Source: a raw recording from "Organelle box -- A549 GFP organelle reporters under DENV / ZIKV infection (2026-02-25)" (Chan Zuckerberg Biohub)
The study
Live A549 human lung adenocarcinoma cells, each well carrying one GFP-tagged organelle marker, were imaged in 3D every 6 hours on a spinning-disk confocal in two uninfected wells, a Dengue-virus well and a Zika-virus well.

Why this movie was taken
It is one of 9 fields from the Zika well (D1) with the EDC4 marker, part of a collection for comparing organelles with and without infection; it was not chosen for what it shows. Left: GFP-tagged EDC4, a P-body marker, as a maximum projection that may not span the cells' whole depth (gamma 0.7, fixed contrast; brightest parts can saturate). Right: label-free phase reconstructed from brightfield, one plane. There are 4 frames, at 0, 6, 12 and 18 h after the first; filming began a few hours after virus was added, exact delay and dose not given. Scale: 0.352 µm per pixel. No channel reports which cells are infected. Cells can move, divide or detach unseen between frames. Bleaching, drift and focus are uncorrected. Fields of one well may overlap and are not independent replicates.

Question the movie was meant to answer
In a well given Zika virus, do the EDC4-GFP signal and the shape, number or appearance of the cells change over 18 h, and if so, how?

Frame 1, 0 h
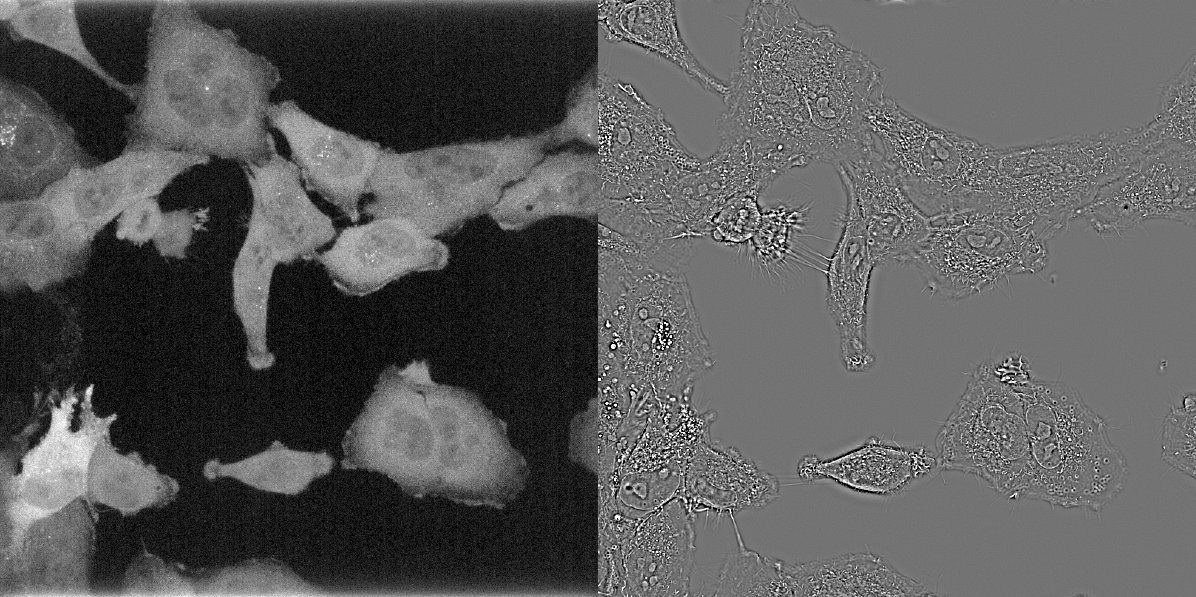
These A549 lung carcinoma cells carry GFP-tagged EDC4, a scaffold of the mRNA decapping machinery. EDC4 brings the decapping enzyme DCP2 together with its activator DCP1. Part of the pool normally condenses with untranslated mRNA into P-bodies, and the rest stays dispersed in the cytoplasm. Zika's RNA genome is translated and copied in that cytoplasm, on remodelled ER membranes. In other work, flaviviruses block the exonuclease XRN1 with fragments of their own RNA and can disrupt P-bodies or recruit their components (PMC3939463), so the puncta could plausibly change here.

A few hours after virus was added, most EDC4 is diffuse: it fills the cytoplasm, is weaker over the nuclei, and forms only a few small puncta, some near nuclei and some along an elongated cell. The exception is a dim cell at the left margin, which already holds a dense cluster of bright granules beside its nucleus, so granular patches are not by themselves a late effect. Expression differs widely. One cell is far brighter than its neighbours, and a spread cell lower at the left margin is visible in phase but almost lacks GFP, so cells are best compared with themselves over time.

Most cells are flat and spread, in a loose, subconfluent network. A small, compact pair trails thin fibres, probably daughters respreading after division, though stressed, retracting cells could look similar. Nothing yet identifies an infected cell, and sparse puncta cannot be blamed on virus without an uninfected comparison.

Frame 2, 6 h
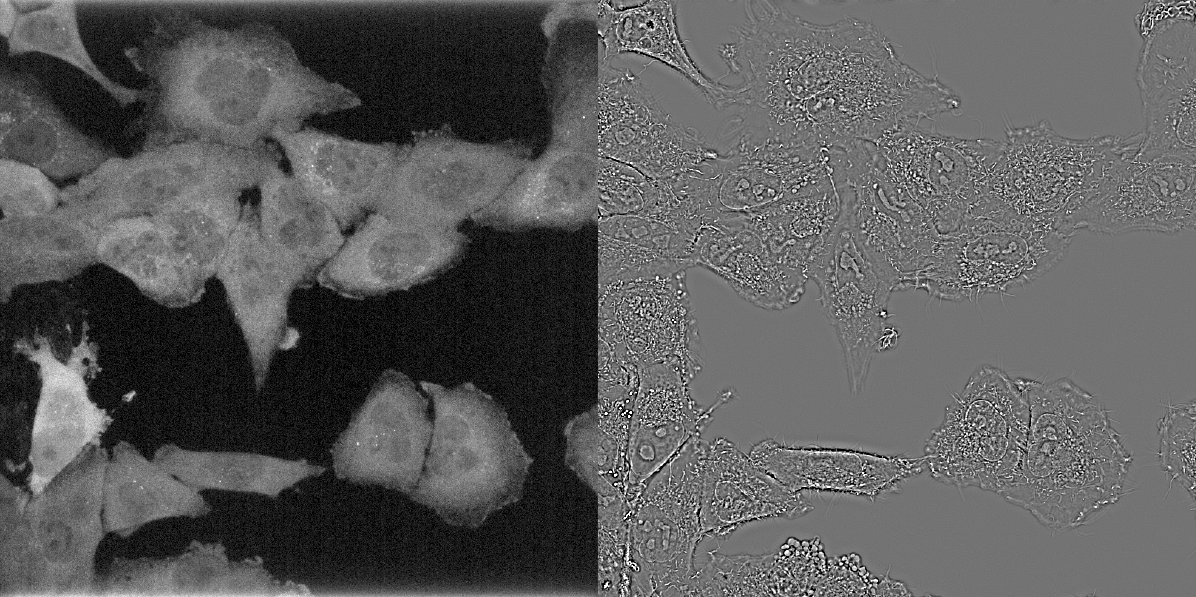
The cells mainly spread and rearrange, and EDC4 shifts only locally. Where the compact pair sat, two flat cells with distinct nuclei now join the neighbouring sheet. This favours the earlier guess of daughters respreading after division over lasting stress, although six unseen hours leave their identity uncertain. The spindle cell has lengthened and now touches a neighbour, and the two large cells beside it are separated by a clear gap. The elongated cell has lost its blunt end and tapers to a point, consistent with ordinary actin-driven migration.

Most EDC4 remains diffuse, but fine granules now gather beside the nuclei of the upper-centre cell, its neighbour at the right edge and one respread cell, while the cluster in the dim left-margin cell has weakened. The elongated cell's row is no longer distinct. P-bodies are mobile and can dissolve or re-form, and focus could also hide some, so this does not amount to dispersal. The brightest cell has narrowed and remains the brightest.

Phase shows the first small signs of stress. Rounded blebs crowd one cell at the lower edge, and a dark-edged body about 2 µm across has appeared beside or over the nucleus of an upper-left cell, possibly an early vacuole. Nothing ties either to Zika.

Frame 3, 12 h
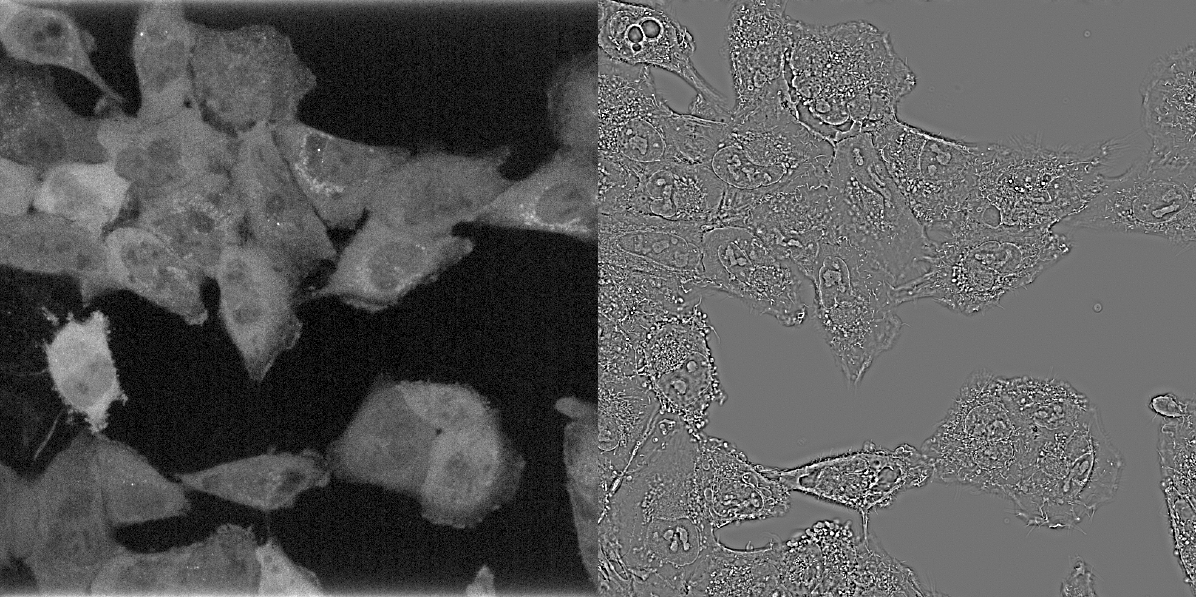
At least two cells are now vacuolating. The upper-left cell holds two large, smooth compartments up to about 8 µm across that exclude EDC4. The spindle cell, still tapered between its neighbours, has a similar EDC4-poor space toward one end, matched by an outlined compartment in phase. At the top of the sheet, an EDC4-poor cleft now borders the broad cell, whose nucleus is no longer clearly outlined by EDC4, perhaps because it is retracting. Zika causes ER-derived vacuolation in other cells (PMC6971992), but two cells are weak evidence and no widespread cell loss is visible.

EDC4 is also more concentrated beside the nucleus in several cells, while most of it stays diffuse. Granules present at 6 h form sharper crescents in the upper-centre cell and its right-edge neighbour, and a weaker cluster appears in a mid-sheet cell. These patches differ from the few sharp, round puncta that look like P-bodies. In other work, West Nile virus recruits P-body proteins to its replication sites, but a field from an uninfected well also shows perinuclear EDC4 patches at this time, so the patches need not reflect virus.

The brightest cell has pulled away from the cell below, becoming compact, with a ragged edge and a thin fibre nearby, probably left by retraction. Beside the spindle cell, the right-hand cell of the large pair has been replaced by two brighter bodies, each with a nucleus and a sharp border, so it probably divided unseen, although a cell moving in could look similar.

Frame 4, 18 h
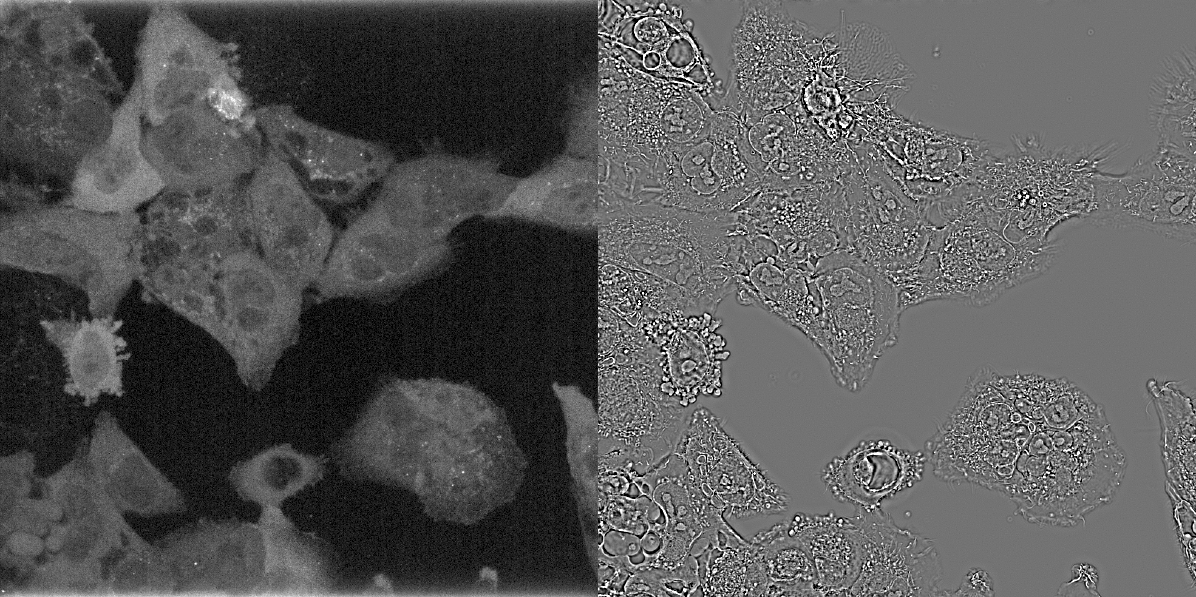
Several cells now vacuolate, contract or bleb, so stress has spread beyond the two vacuolated cells seen at 12 h. The upper-left cell's largest vacuole has grown from about 8 to 11 µm, and EDC4-free compartments open in a mid-sheet cell and around the nucleus of the upper-centre cell. The spindle cell has rounded up around a single EDC4-poor space about 13 µm wide, probably its earlier vacuole enlarged. At the lower left, rounded compartments that do contain EDC4 crowd the cells, so they may be cytoplasm-filled blebs instead. The brightest cell has shrunk to roughly two-thirds of its 12 h area and sprouted blebs, suggesting cortical contraction and possibly early death. At the top of the sheet, the broad cell seems to have collapsed into a compact, bright remnant, leaving faint fibres on the substrate; its brightness probably reflects condensation.

In other work Zika causes ER-derived vacuolation and paraptosis-like death (PMC6971992), which fits. Three uninfected fields imaged at the same times stay flat and fill in without such vacuoles, which makes phototoxicity or culture stress alone less likely, although no marker shows which cells are infected.

EDC4 has no uniform response. In the upper-centre cell, the crescent has broken up, leaving granules along the edges of the new compartments; the right-edge crescent has faded, and the former pair gains puncta. This weakens the idea of steady perinuclear recruitment.

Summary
EDC4 scaffolds the mRNA decapping machinery. It exchanges between a dispersed cytoplasmic pool and P-bodies, where it condenses with untranslated mRNA. Zika translates and copies its RNA in the same cytoplasm, on remodelled ER, so infection could disturb this balance.

At 0 h most EDC4 is diffuse, with few puncta apart from one dense cluster in a dim cell, and expression varies widely. By 6 h the cells mainly spread and rearrange: the compact pair is apparently replaced by two flat cells in the sheet, probably respread daughters. Fine granules gather beside some nuclei, and one cell blebs. At 12 h those patches sharpen, the brightest cell has retracted from its neighbour, and an upper-left cell and the spindle cell hold large vacuole-like spaces. One cell of the large pair has probably divided. At 18 h the vacuoles are larger, EDC4-free compartments open in the mid-sheet and upper-centre cells, the brightest cell blebs, and the spindle cell rounds up. A broad cell at the top of the sheet has probably collapsed into a bright remnant. Many neighbours remain spread, so stress is patchy, with no general loss of cells.

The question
Yes for cell shape, not clearly for EDC4. Vacuolation is plain in two cells at 12 h, and vacuoles, blebbing and contraction affect several cells by 18 h, compared with mostly flat cells at 0 and 6 h. Cell cover rises from about 39 to 53% by 12 h, then stalls. Two other fields of this Zika well also develop large EDC4-poor spaces, whereas three fields from the two uninfected wells show no comparable vacuoles and keep filling in, reaching about 65 to 85% cover. The vacuolation is therefore associated with the Zika well, and ER-derived vacuoles are known in Zika infection (PMC6971992). One infected well and no infection marker cannot prove the cause. In another study, unmodified A549 cultures showed no obvious loss six days after low-dose Zika (PMC7349056), so timing and dose matter.

EDC4 shows no uniform change. Granular patches sharpen at 12 h, then scatter or fade at 18 h, while other cells gain puncta; P-bodies are not generally lost. Similar perinuclear patches occur in an uninfected field. Diffuse signal falls by about 40%, against roughly 13 to 23% in the uninfected fields and 21 to 32% in the other Zika fields, so bleaching or spreading explains part of it and a virus effect is not established. Cell number cannot be judged reliably because cells move, overlap and cross the field edge.

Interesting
1. Rounded structures may be of two kinds. Mid-sheet, upper-centre and spindle-cell spaces at 18 h exclude EDC4, as vacuoles would, but some lower-left spheres contain it, suggesting cytoplasm-filled blebs. Moderately sure. ER and membrane markers, with viral envelope staining, would separate ER-derived vacuoles from blebs and link either to infection.

2. The brightest EDC4 cell retracts by 12 h and blebs by 18 h. Its signal falls by about as much as the field's even as it shrinks, so compaction does not concentrate it visibly. High expression might sensitise cells, but confidence is low from one cell. Expression could be compared with later blebbing across infected and uninfected wells, adding a caspase reporter.

3. The two large paired cells share a clear gap at 6 h, but three bordered, nucleated bodies occupy their place at 12 h. By 18 h one wedge keeps its border, the other borders blur in EDC4, phase shows small rings along them, and puncta increase. Unseen division of one cell is likelier than overlap, fusion or engulfment, but I am unsure. A membrane label, 3D stacks and imaging every few minutes would decide, and DCP1 staining would test whether the puncta are P-bodies.

